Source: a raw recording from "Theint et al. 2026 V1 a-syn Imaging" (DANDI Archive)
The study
Lewy body dementias involve alpha-synuclein aggregates in cortical neurons and impaired visual perception. The authors inject primary visual cortex (V1) of Thy1-jRGECO1a mice with alpha-synuclein pre-formed fibrils, which seed aggregates, or a control solution, and image the awake mice through a cranial window over the following months.

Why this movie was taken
It is one of many recordings made to compare spontaneous and visually evoked activity between groups and over time. This one shows mouse 323, awake and head-fixed before a black screen, 4 months after injection; the file does not say which injection it got. Two-photon imaging, upper layers of V1. Left: fluorescence of jRGECO1a, a red calcium indicator that brightens in neurons and their processes when they fire; aggregates are not reported. Right: same field, dF/F against each pixel's 30th percentile in this clip, 0% black to +69% white, smoothed; faint flickering grain is photon noise. Excerpt of 600 of 3000 raw frames (10 Hz), 4 averaged per frame: 150 frames, 0.4 s apart, 0 to 59.6 s. Pixels 1.1 µm. Frames rigidly aligned; motion in depth and bleaching not corrected. No stimulus.

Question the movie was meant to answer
Which cells show calcium changes without visual stimulation, how often, how strongly, and are they coordinated?

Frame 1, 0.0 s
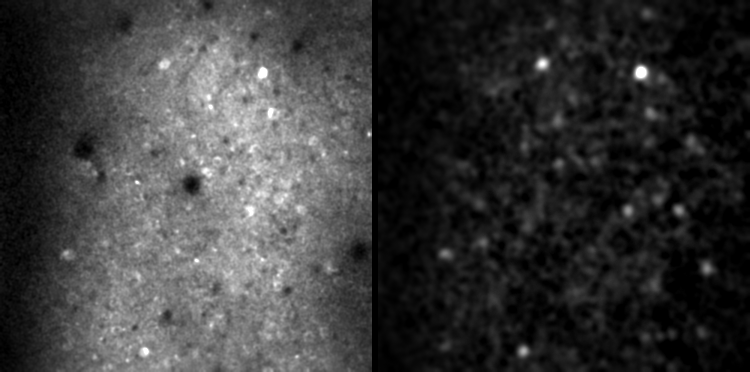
This is a patch of upper-layer primary visual cortex in an awake mouse. The Thy1 promoter drives jRGECO1a mainly in excitatory pyramidal neurons. When such a neuron spikes, voltage-gated channels admit calcium and the sensor binds it and brightens within tens of milliseconds. It then fades as calcium is pumped out, with a half-decay of about 110–180 ms in other Thy1-jRGECO1a mice (PMC6181368) and about 390 ms with viral expression (PMC4846379). A burst therefore outlasts its spikes, but can be gone within one or two 0.4 s frames. Scattered compact cell bodies sit in a diffuse glow of neuropil, the mesh of dendrites and axons too fine to resolve here; the larger dark round gaps are probably blood vessels, which lack the sensor.

With a black screen, activity should arise from recurrent cortical input, thalamic drive and arousal or movement. The recording asks which cells fire, how often and whether together. Alpha-synuclein aggregates could alter that balance, but they are not visible here and this mouse's injection is unknown.

At the start the network is in a sparse state: two somata in the same part of the field are well above baseline, one at the top of the dF/F scale, and a handful of others are weakly raised, while most cells and the neuropil stay near baseline. Those calcium rises may have begun before the clip, so one frame cannot show whether these cells are coordinated.

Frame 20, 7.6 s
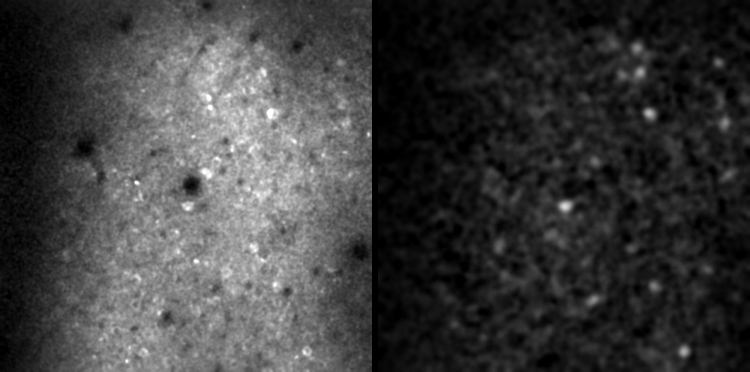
The network swings from scattered strong bursts into a near-silent lull and back to a broad rise, with the active cells changing along the way. Both strongly active somata have faded by 0.8 s, when two other neurons reach the top of the scale. By 1.2 s more than a dozen somata are raised over brighter neuropil. One further neuron bursts alone at 2.8 s. From 3.2 s somata and neuropil sink, reaching or passing below baseline at 4.0 s; after partial rebounds at 4.4 and 5.2 s, both recover from about 6.0 s.

Because neuropil pools many axons and dendrites, its fall with the somata suggests a shared drop in drive, perhaps from arousal or recurrent input. The vessels and fine bright spots stay in place, and the spots lose at most about a tenth of their contrast, so a large depth shift is unlikely.

The recovery peaks at 7.2 s as a broad co-activation: one soma reaches the top of the scale, the brightest cell from the start and another are strongly raised, and weaker somata accompany them over raised neuropil. At 7.6 s these have dimmed and a neuron beside the central vessel is newly active. So individual neurons take turns, probably within a shared, fluctuating level of excitability.

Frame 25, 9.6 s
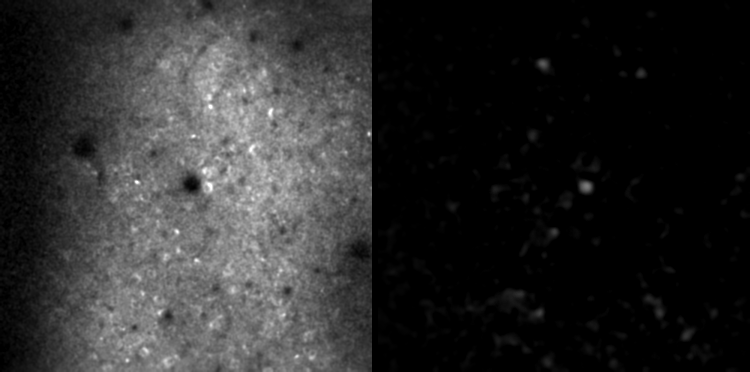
Single neurons keep firing in brief, separate bursts, and the field then falls into a second lull. A cell near the edge of the field goes from weakly raised to the top of the scale at 8.0 s and is almost gone by 8.4 s. A neuron against the central vessel, distinct from the one active beside it at 7.6 s, peaks at 9.2 s and is already much dimmer at 9.6 s. Onset within one frame suggests short spike bursts, followed by calcium clearance.

Around these peaks, the field dips at 8.4 s, recovers at 8.8 s with several somata in one half raised together over brighter neuropil, then drops mostly below baseline at 9.6 s. Shared drive that rises and falls could produce this. One recurrently bright soma shows how calcium and static signal differ: its ring of cytosol dims at 8.4 and 9.6 s and brightens at 8.0, 8.8 and 9.2 s, while a bright crescent on one side of it stays in place throughout, probably indicator that does not respond to calcium. Nearby fine spots also keep their positions and contrast. The soma therefore looks partial because its calcium fell, and the dips are probably a real drop in activity, although a small depth shift cannot be excluded.

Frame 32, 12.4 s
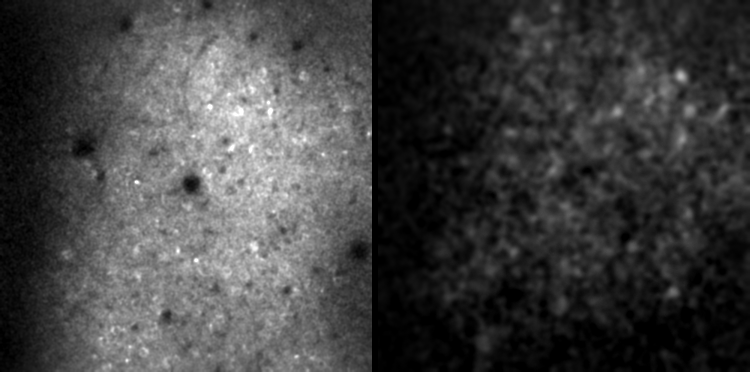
The network alternates between near-silence and broad, weak activation, ending in the most widespread neuropil rise of the past few seconds. The neuron against the central vessel drops out by 10.0 s, when almost nothing exceeds baseline. At 10.4 s neuropil rises together with a few scattered somata; by 11.2 s the signal is weaker, with one soma staying raised through 11.6 s.

At 12.0 s nearly everything falls below baseline, then at 12.4 s neuropil rises again, strongest in one part of the field, where several somata that were not prominent at 10.4 s are now raised. This regional pattern fits a local surge of shared synaptic input recruiting a loose group of cells, but one frame cannot establish an ensemble.

The 12.0 s dip is sharp, with the whole field losing about 14% of its signal within 0.4 s, yet the persistent fine spots keep their contrast, as they would not if the tissue had left focus or the illumination had dimmed. A synchronous fall in neuropil calcium is therefore the likelier cause: in other Thy1-jRGECO1a mice the indicator's half-decay is 110–180 ms (PMC6181368), fast enough for such a drop.

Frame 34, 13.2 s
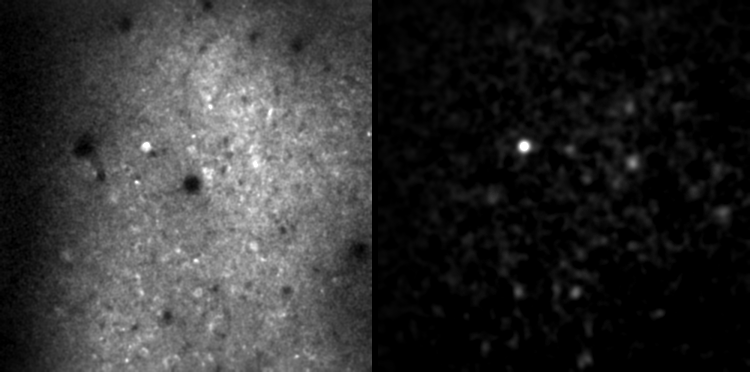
One neuron fires strongly as the broad activation around it fades, so its output separates from the shared signal. This cell, lying between the central vessel and the large vessel near the dim edge of the field, is indistinguishable from neuropil at 12.4 s. It reaches the top of the scale at 12.8 s and is still there at 13.2 s. A burst of spikes probably loaded it with calcium, and continued firing or slow clearance keeps it bright. Because neuropil drops over the same 0.4 s, a field-wide brightness change cannot explain it.

The somata raised together at 12.4 s do not stay active as a group: by 13.2 s their region is near baseline, and a few scattered cells elsewhere are weakly raised, one of them holding its 12.8 s level while neuropil falls. This weakens the case for a sustained local ensemble. Streaked, doubled signals there at 12.8 s suggest brief tissue movement, so a soma that flashes only in that frame is uncertain.

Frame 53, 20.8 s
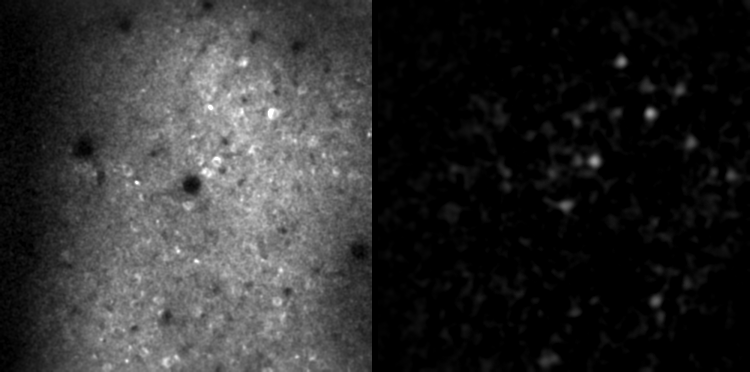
The network passes through a broad, moderate activation and a quiet spell, then recruits several neurons strongly together. The firing cell from 13.2 s is back at neuropil level by 14.4 s, as expected once firing stops and calcium is cleared. As neuropil rises between 14.4 and 15.6 s, a distant soma reaches the top of the scale at 15.2 s and another is strongly raised. The 13.2 s cell also returns, and at 16.0 s it brightens further although neuropil is falling, so it probably burst again.

From 16.8 to 18.4 s nearly everything lies at or below baseline. At 19.2 s two somata beyond the central vessel lead the recovery, one at the top of the scale; by 19.6 s both are overtaken by several others in that half of the field, one nearly at the top, over raised neuropil. They far exceed that background, so depth movement alone is an unlikely cause; a shared surge of recurrent or arousal-linked input is a plausible one.

By 20.8 s neuropil has fallen, the brightest 19.6 s cell is dimmer and most of its strong partners have faded, while other somata, including two beside the central vessel, have risen. Activity thus turns over between cells within about a second, suggesting loose, brief recruitment. One episode cannot establish a fixed ensemble.

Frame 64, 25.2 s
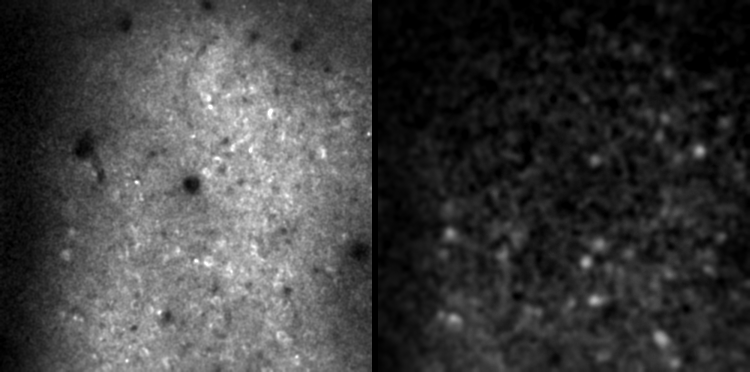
The network extends its co-activation into a stronger peak, collapses, then recruits different cells. At 21.6 s three widely separated somata reach the top of the scale and a fourth is strongly raised, with more than a dozen weaker ones over brighter neuropil. The recurrently bright soma has strengthened and the others have risen to prominence, including one beside the central vessel, distinct from its bright neighbour at 20.8 s. More neurons are raised at once than independent firing would be expected to give, which supports shared drive with changing membership.

By 22.0 s neuropil is already below baseline while two of these cells still stand out, and by 22.4 s the field is almost silent, with only faint traces, consistent with calcium clearance. A soma near the dim edge stays modestly raised from 22.4 to 24.4 s while others turn over around it, suggesting sustained firing. The neuron between the central and large vessels that burst earlier is active again at 22.8 s.

Neuropil then rises broadly at 24.4 s and by 25.2 s is strongest in the part of the field beyond the central vessel that held few active cells at 23.2 s, with several somata raised there. Local input could explain this. The fine spots are slightly weaker at 25.2 s, so a small focus change may contribute.

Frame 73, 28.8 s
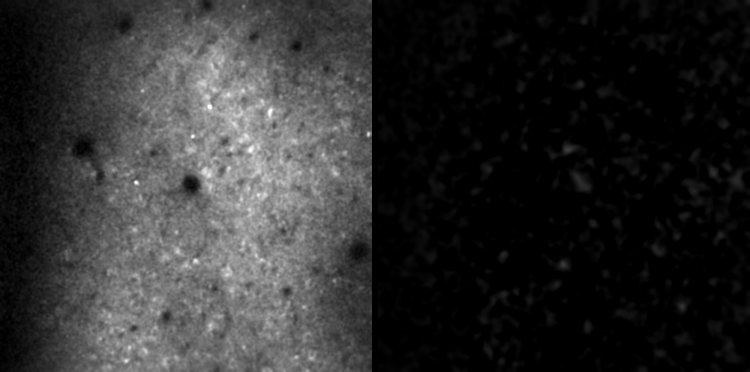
The network carries its activation to a broad peak, swaps active cells, and then drops into its quietest state of this interval. At 25.6 s neuropil brightens across most of the field and two new somata come close to the top of the scale. Eleven of the 19 somata raised at 25.2 s are still raised, two of them more strongly, so their earlier signal was probably firing rather than a passing change of focus.

At 26.0 s those peaks have mostly faded and the neuron that was brightest at the start of the clip is strongly active again. By 26.4 s it too has faded and two other, well-separated somata are brightest, which again suggests shared excitation reaching changing cells. One soma far beyond the central vessel outlasts this turnover, fading by 26.4 s, and is weakly raised again at 27.6 s.

After a field-wide fall at 27.2 s, only a sparse set recovers: one neuron beside the central vessel is raised at 27.6 s, a different neighbour at 28.0 s. At 28.8 s nearly everything is below baseline. Soma outlines fade with it, but the fine bright spots keep their contrast, so withdrawn drive and calcium clearance are the likelier cause.

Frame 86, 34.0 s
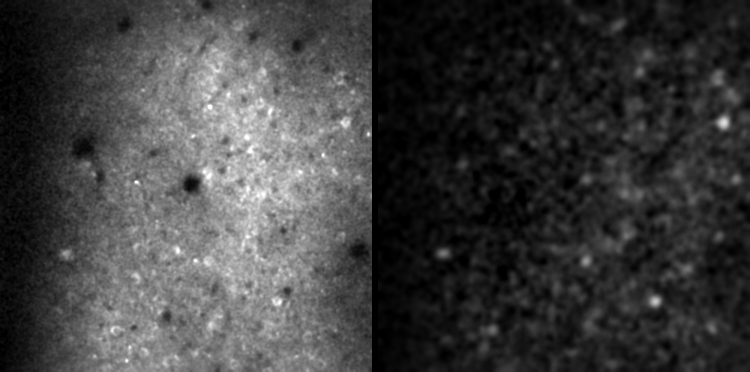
The network runs through three more rounds of brief recruitment, each drawing in a largely different group of cells. At 29.2 s neuropil rises and one neuron between the central and large vessels comes close to the top of the scale, then fades to weak, scattered activity by 29.6 s. At 30.4 s several neighbouring somata among the small vessels at one edge of the field brighten together over locally raised neuropil, and one beside a vessel nearly reaches the top of the scale. Two of these cells are still clearly raised at 30.8 s and leave faint traces at 31.2 s, as expected from calcium clearance. At 32.4 s a tight pair of neurons elsewhere is brightest instead. This local clustering suggests shared input, but not a fixed ensemble.

One neuron recurs: it is modestly raised at 30.4 s and strongly raised at 32.4 and 34.0 s. Between these, at 32.8 and 33.2 s, somata and neuropil fall below baseline together while the fine spots keep their contrast, so this was probably a real field-wide lull, and the neuron fired in separate bouts. The pair does not return at 34.0 s, whereas neuropil and other somata do, so excitation came back to a changed set of cells.

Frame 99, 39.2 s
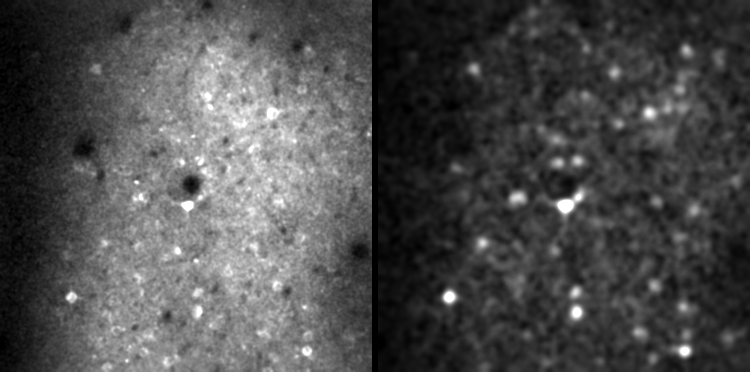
The network passes from firing by single neurons through two broad co-activations, the second the widest since the clip began. At 34.4–34.8 s one neuron is at the top of the scale while neuropil falls from moderately raised to near baseline, so it can burst without much shared drive. At 35.2 s it stays bright and another cell joins it at the top over raised neuropil. After a weaker spell, a broad rise at 36.4 s brings a neuron beside the central vessel to the top of the scale, with at least five others strongly raised. At 36.8 s only that cell and one farther away stay intense. The vessel-side cell declines through 37.6 s and is gone by 38.4 s, as expected from calcium clearance after a burst.

At 38.8 s about twenty scattered somata rise together, several at the top of the scale, and by 39.2 s the number approaches forty over much brighter neuropil, the strongest a cell against another side of the same vessel. Its tapered shape may include the base of a dendrite or a close neighbour. A surge of recurrent or arousal-linked input could recruit these cells. Most had already risen 0.4 s earlier and the fine spots keep their contrast, so the co-activation is probably real, although a dim halo beside the vessel suggests slight movement.

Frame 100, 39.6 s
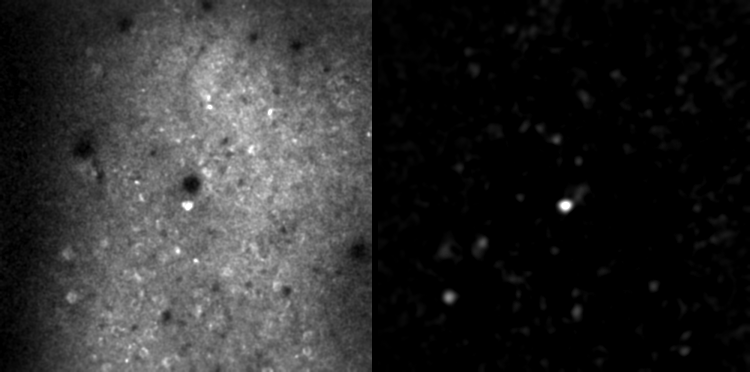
The broad co-activation collapses within 0.4 s, leaving one neuron strongly active: the cell against the central vessel is still at the top of the scale while neuropil falls below baseline and most other somata drop to faint traces. A field-wide loss of brightness cannot produce that contrast, so this cell was probably driven by an intense spike burst whose calcium has not yet cleared, or is still firing. A soma farther from the vessel also stays moderately raised, plausibly the decaying tail of its own burst.

The other cells fell about as fast as this indicator can: with the 110–180 ms half-decay measured in other Thy1-jRGECO1a mice (PMC6181368), only about 8–21% of a rise would remain after 0.4 s. Their joint fall therefore suggests that firing stopped in most cells at nearly the same time, as if a shared drive had been withdrawn. The dim halo beside the vessel has gone and the persistent cell has lost its taper, so focus may have shifted slightly, but the fine spots keep their contrast across both moments. Movement therefore does not explain the collapse, nor does it make the wide co-activation before it an artefact.

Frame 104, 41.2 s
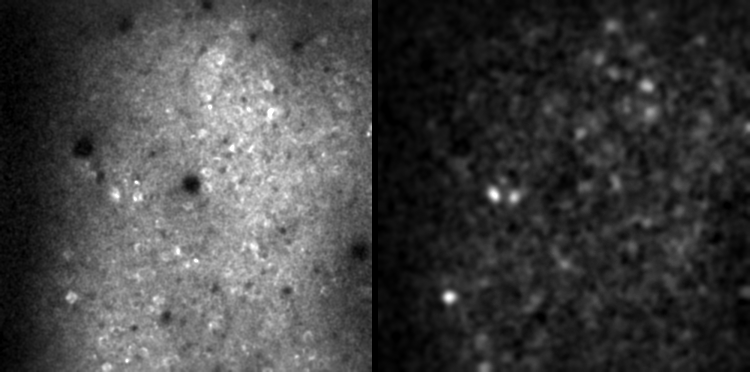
The network hands activity from one intensely firing neuron to several others as broad excitation returns. The cell against the central vessel stays at the top of the scale through 40.0 s, is smaller and dimmer at 40.4 s, faint at 40.8 s and gone by 41.2 s. That stepwise decline, continuing while neuropil rises, fits calcium clearance after firing stops.

At 40.8 s two neighbouring neurons between the central vessel and the large vessel near the dim edge light up, and both strengthen by 41.2 s, so they probably kept spiking. The soma with the moderate tail at 39.6 s had almost faded by 40.4 s and now approaches the top of the scale, indicating a fresh burst. Several somata across the field also rise more weakly over brighter neuropil, consistent with shared drive.

Another neuron reaches the top of the scale at 40.8 s and is only faintly raised by 41.2 s. That speed is compatible with a short burst followed by clearance, and it falls while neuropil is still rising, so its firing ended independently of the shared signal.

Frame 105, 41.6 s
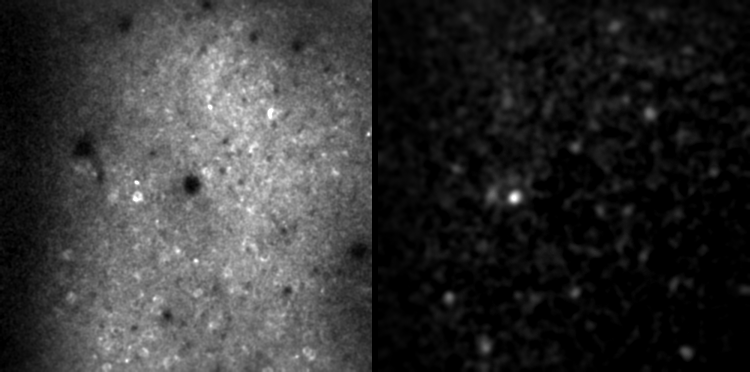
The shared excitation of 41.2 s collapses within 0.4 s, but the two neighbouring neurons between the central vessel and the large vessel near the dim edge part ways. The one nearer the central vessel brightens further, close to the top of the scale, while its partner drops to a faint trace and neuropil falls to or below baseline. A field-wide dimming cannot brighten one cell, so this neuron probably kept spiking, and the pair's joint rise does not mean they are locked together.

The soma near the dim edge that peaked at 41.2 s is now only moderately raised, and one of the cells beyond the central vessel persists while its neighbour vanishes.

The partner loses roughly 60% of its signal in 0.4 s, a rate that calcium clearance alone can produce if it stopped spiking. The large vessel's outline has changed slightly, so a small focus shift may add to the difference, but the fine spots, including one next to the bright neuron, keep their contrast, which makes firing the main explanation.

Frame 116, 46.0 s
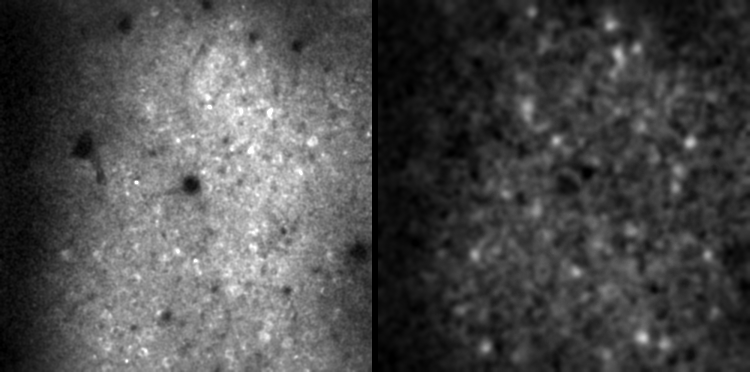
The network goes through separate bursts and two deep lulls, then rebounds broadly but without intense firing. At 42.0 s the neuron that outlasted its partner is still clearly raised, and two other well-separated somata are strongly active; all three fade by 42.4 s, when two neighbours at the opposite edge are raised instead. At 42.8 s the field falls below baseline, and by 43.2 s one soma near the dim edge stands out over near-silence.

At 44.0 s another neuron, far beyond the central vessel, is raised; by 44.4 s it nearly reaches the top of the scale, probably through continued spiking, as several somata in that half of the field rise more weakly. At 45.2 s almost everything is again below baseline.

By 46.0 s neuropil rises across most of the field with more than twenty scattered somata, more than independent firing would be expected to give, but none matches the 44.4 s peak and that cell does not return. Shared drive is the likelier cause, since the fine spots keep their contrast. The large vessel's branch looks longer and a dark crescent borders the central vessel in dF/F, so a slight tissue shift may still inflate some of the somatic signals.

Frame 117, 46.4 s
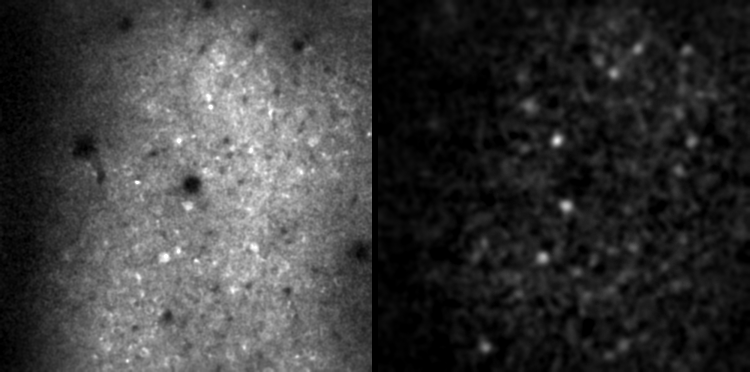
Broad, weak activation gives way within 0.4 s to strong signals in a few neurons. Two well-separated somata, one against the central vessel and one between it and a smaller vessel farther from the large one, rise from neuropil level, while a third on the central vessel's opposite side strengthens from its moderate level at 46.0 s. All three are also bright in raw fluorescence as neuropil falls, so field-wide dimming cannot explain them; spike bursts probably do. Their near-simultaneous rise could reflect common input, but chance overlap is equally possible.

Most somata raised at 46.0 s drop out, including a bright one at the far end of the field, though fewer than half persist weakly. The dark crescent at the central vessel has also gone, so a small focus shift is possible. However, the fine bright spots keep their contrast while the soma outlines fade, which is what falling calcium in those cells would produce.

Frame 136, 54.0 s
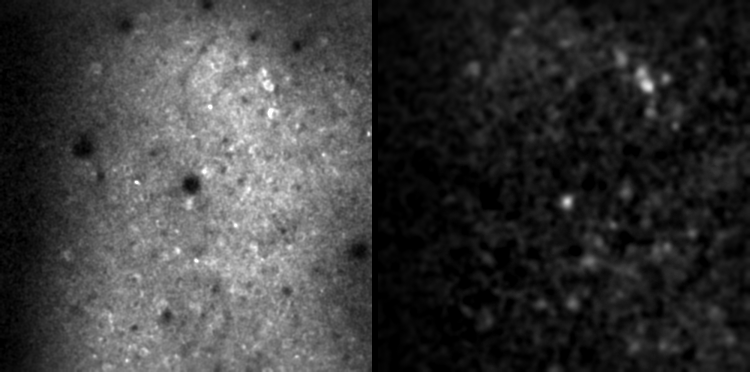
The network again passes from a few intense bursts through a lull to local recruitment. The cell against the central vessel peaks at the top of the scale at 46.8 s and fades by 47.6 s, while the neuron beyond it that was raised at 46.4 s strengthens to the top by 47.2 s. At 47.6 s a new neuron beside a small vessel joins at similar strength over brighter neuropil. Both collapse at 48.0 s, when the whole field falls below baseline, and the field stays quiet until about 50.0 s. The fine spots keep their contrast, so reduced drive probably explains most of this lull.

Isolated cells then take turns: one nearly reaches the top of the scale at 51.2 s. At 52.0–52.4 s neuropil rises, and four neighbouring somata in a row far from the large vessel brighten, strongest at 52.4 s and gone by 53.2 s. Each has a soma outline, and they were active at different times earlier, so they are probably separate neurons sharing a brief local input rather than a strip carried into focus.

The vessel-side cell is active again from 53.6 s, and at 54.0 s a tight group of neurons elsewhere brightens, some with dark nuclei. Neuropil is only modestly raised, so local input to the group is plausible.

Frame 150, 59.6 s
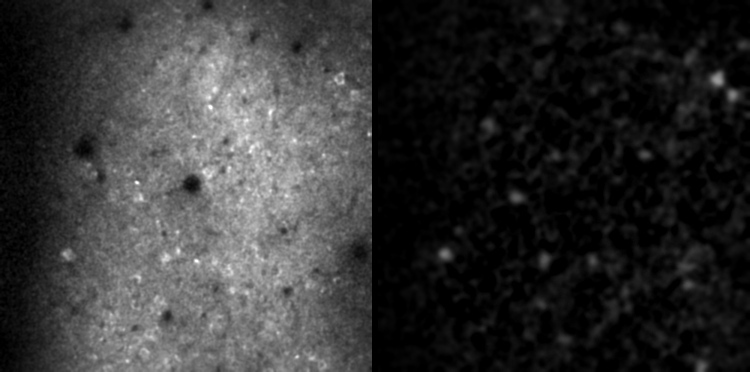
The network runs once more from shared activation to a few intense bursts and then a lull, ending with a brief paired burst. Neuropil peaks across most of the field at 54.4 s, when the tight group is brightest, two of its cells at or near the top of the scale. By 54.8 s the group is fading and two other somata become brightest. By 56.0 s neuropil has fallen, yet three well-separated neurons are at or close to the top of the scale, so spike bursts probably explain them better than field-wide brightening. Two leave traces at 56.4 s and all are gone by 56.8 s. The vessel-side cell remains moderately raised until 55.2 s, drops out, and reappears weakly at 57.6 s.

A soma near the dim edge is weakly raised at 56.8 and 57.2 s, then stands out at 58.8 s as almost everything else sinks below baseline, and is still raised at 59.6 s. This suggests sustained or repeated firing. The fine spots keep their contrast in this lull, so reduced drive is its likelier cause.

At 59.2 s two neighbouring neurons in a far corner brighten, one strongly; by 59.6 s that one has dimmed by about half while its partner, with a dark nucleus, holds. The clip therefore ends in sparse firing by changing cells, with no fixed ensemble established.

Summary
Upper-layer V1 pyramidal neurons admit calcium when they spike, and jRGECO1a reports it as a brightening that briefly outlasts the burst. With no stimulus, firing probably reflects recurrent input, thalamic drive and arousal. Over the minute, the network alternated between three conditions. In sparse firing, single neurons burst strongly over quiet neuropil, as between the central and large vessels at 12.8–13.2 s and beside the central vessel at 39.6–40.0 s. In broader episodes, many somata brightened with neuropil (7.2, 21.6, 25.6, 36.4, 38.8–39.2, 46.0, 54.4 s). In lulls, nearly everything sank to or below baseline (4.0, 10.0, 12.0, 33.2, 42.8, 48.0 s). Active cells usually changed within about a second, although many returned later. The simplest reading is fluctuating shared excitability, with individual neurons crossing threshold at different times. Small depth movements occurred, but fine static spots kept their contrast while the diffuse signal varied by about 17% between lulls and peaks, so the swings are probably mostly neural. The clip ended in sparse firing at 59.6 s.

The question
Largely, for this one minute. About 200 somata across the field show spontaneous calcium rises, a typical one about four times, most rises lasting a single 0.4 s frame. Around nine are clearly above their local neuropil at once, falling to almost none in lulls and reaching about thirty or more at 39.2 s. The strongest saturate the +69% display, so their true peaks are unknown. The clearest single-cell events are at 13.2, 39.6 and 41.6 s, where neurons stay bright while neuropil falls. Coordination is real but loose: with local neuropil subtracted, the number of active cells varies about three to four times more than expected if cells fired independently, and exceeds that chance level at 21.6, 38.8–39.2 and 46.0 s. Pairwise correlations are nevertheless very weak (mean about 0.01, slightly higher within 30 µm), membership changes, and no fixed ensemble is established. Selecting cells from the same minute and uncorrected depth shifts remain limits. An alpha-synuclein effect cannot be judged from one mouse of unknown treatment.

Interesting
1. A soma near the dim edge is raised in about a fifth of all frames, including 0.0, 34.0 and 59.6 s, and two far-corner neighbours bright at 59.2 s are weakly raised at 34.0 s. This could mean a recurrently active minority within the changing set, or noise and preferred focus at the dim edge. Moderately sure of the recurrence, unsure of its cause. Test: follow the same cells across the full recording and sessions, with volumetric imaging.

2. Active neurons differ in appearance: the 13.2 s cell looks filled, whereas many others, such as the late far-corner cell, have a dark nucleus. Filling could mean a section above or below the nucleus, or sensor entering the nucleus of a stressed cell. The first is likelier, because this sensor carries a nuclear export signal and no nuclear filling was seen in Thy1-jRGECO1a lines (PMC6181368). Test: z-stacks and nuclear staining, compared with later survival.

3. Fine spots, including one between the central and large vessels, persist through lulls with little change in contrast, and one crescent stays fixed while the soma around it dims and brightens. They could be indicator accumulated in lysosomes, reported for jRGECO1a (PMC4846379, PMC6181368), or lipofuscin; fairly sure they do not report firing. Test: spectral imaging and LAMP1 staining, with phospho-synuclein staining to check for any relation to aggregates.

